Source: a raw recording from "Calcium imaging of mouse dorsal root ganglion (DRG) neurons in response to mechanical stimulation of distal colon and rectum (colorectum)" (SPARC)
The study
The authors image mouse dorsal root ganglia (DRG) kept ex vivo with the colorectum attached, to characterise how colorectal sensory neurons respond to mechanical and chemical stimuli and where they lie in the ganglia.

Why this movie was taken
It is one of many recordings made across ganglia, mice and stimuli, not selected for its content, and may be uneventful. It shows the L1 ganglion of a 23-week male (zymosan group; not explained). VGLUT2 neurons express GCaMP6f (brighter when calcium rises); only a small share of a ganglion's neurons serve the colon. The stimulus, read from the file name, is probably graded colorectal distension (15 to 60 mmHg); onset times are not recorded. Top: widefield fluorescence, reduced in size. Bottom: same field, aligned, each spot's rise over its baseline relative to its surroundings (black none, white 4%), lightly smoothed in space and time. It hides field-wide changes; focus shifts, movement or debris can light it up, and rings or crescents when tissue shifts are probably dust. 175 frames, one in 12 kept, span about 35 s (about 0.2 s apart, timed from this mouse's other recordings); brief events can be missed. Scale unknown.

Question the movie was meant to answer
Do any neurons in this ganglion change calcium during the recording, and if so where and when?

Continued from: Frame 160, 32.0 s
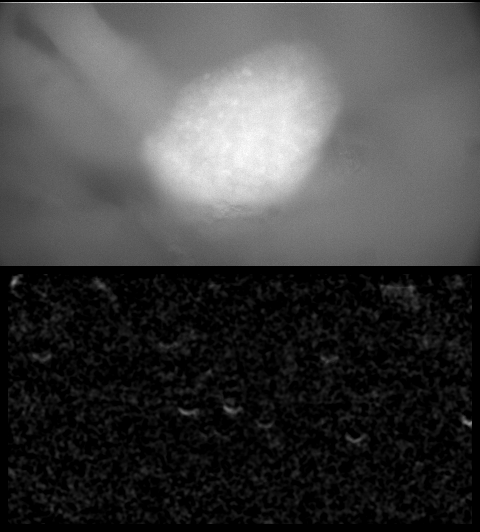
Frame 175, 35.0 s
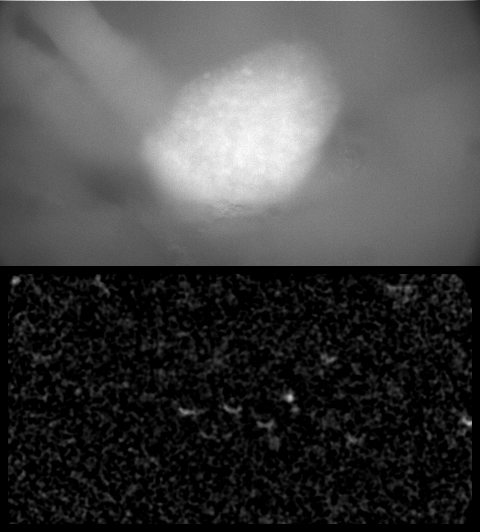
A neuron on the side of the ganglion away from the trunk raises its calcium, the strongest response since the first edge neuron. Its soma-sized spot is at background at 33.0 s, faint at 33.4 s, distinct by 34.0 s and strongest at 34.4-34.6 s, while the dust crescents hold still, so movement explains it poorly. A build-up over about a second suggests repeated spikes adding calcium faster than it is cleared. The cell is still bright at 35.0 s. It lies apart from both early responders, so it is a different cell. It starts about two seconds after the tissue returned to rest, so it is probably spontaneous or a late after-effect rather than a direct answer to stretch.

The fainter spot beside it is where the second early responder fired at 7-9 s, nearly two soma widths away. It rises from about 33.2 s and is still climbing at 35.0 s, when its neighbour has begun to fall, so that neuron is probably firing again; scattered light should have followed the brighter cell.

The small trunk-side soma gives another brief transient at about 32.8 s. The broad patch low in the ganglion brightens again at about 32.8 s and wavers, while the upper-ganglion site sinks back below its surroundings by 34 s.

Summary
Sensory neurons in the L1 ganglion carry signals from peripheral endings to the spinal cord. When spikes invade a soma, calcium enters and GCaMP6f brightens, then dims as calcium is cleared. Here several neurons did this, mostly at different times, while most stayed quiet. A small upper-margin soma faded over the first seconds. An edge neuron on the side away from the trunk rose from about 0.4 s, peaked at 7 s and was gone by about 9 s. A second fired at 7-9.5 s and probably again from 33.2 s. A trunk-side soma gave brief transients at 2.0, 3.4, 7.8-9.1, 9.9 and 32.8 s, and a neighbour was active at 9-12.5 s. An upper-ganglion neuron fell below its surroundings at about 7.8-16.5 s, then held a weak plateau that waned after 28 s. A small neuron low in the ganglion fired repeatedly at 26.4-31.2 s. A further neuron rose from 33.2 s and stayed bright to the end. The tissue moved in four growing steps, at about 6.8-11.5, 13.3-18.0, 19.7-24.5 and 26.2-31.2 s, returning to rest between them.

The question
Yes: several neurons change calcium, though few can be tied to distension. The strongest cases are the edge neuron (0.4-9 s), also visible in the fluorescence itself, the second neuron (7-9.5 s) and the late neuron (33.2-35.0 s). The trunk-side soma, its neighbour and the low neuron are smaller but stand above other sites in the fluorescence. The plateau is weaker and the broad low patch uncertain. The four steps probably mark the pressures, because another distension recording of this ganglion shows the same pattern, the shear recording does not, and earlier work used 5 s steps of 15, 30, 45 and 60 mmHg [PMC6513768]. On that reading the edge neuron fired before any stimulus and the late neuron after the last, so both were probably spontaneous. The low neuron, active through the largest step, is the best distension candidate. The pressures are inferred, and a field-wide change would be hidden.

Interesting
1. The low neuron fired in separate bursts only while the largest step was held, apart from weak activity in the first 1.4 s. The same site is active mainly in the later steps of two other distension recordings and silent under shear. High-threshold splanchnic afferents respond above about 40 mmHg [PMC6288476], so it may be one. Confidence is moderate to low, since movement coincides. Repeated steps with logged pressure, and nerve block, would test it.

2. The late neuron and the second responder lie nearly two soma widths apart and rose together from about 33.2 s, yet the second fired alone at 7-9.5 s. In mice with colonic inflammation, gap-junction coupling between the satellite glia of neighbouring neurons increases [PMC4602093], so co-activation is possible in this zymosan-group animal, but one coincidence could be chance. Longer recordings with gap-junction block, compared with controls, would decide.

3. The upper-ganglion neuron switched between a low and a higher calcium level lasting about ten seconds each, without following the steps. A pause and return of tonic firing would explain this; slow focus drift is less likely, because the switch at about 16.7 s came while the tissue was held still. A calcium-insensitive reference fluorophore would check it.

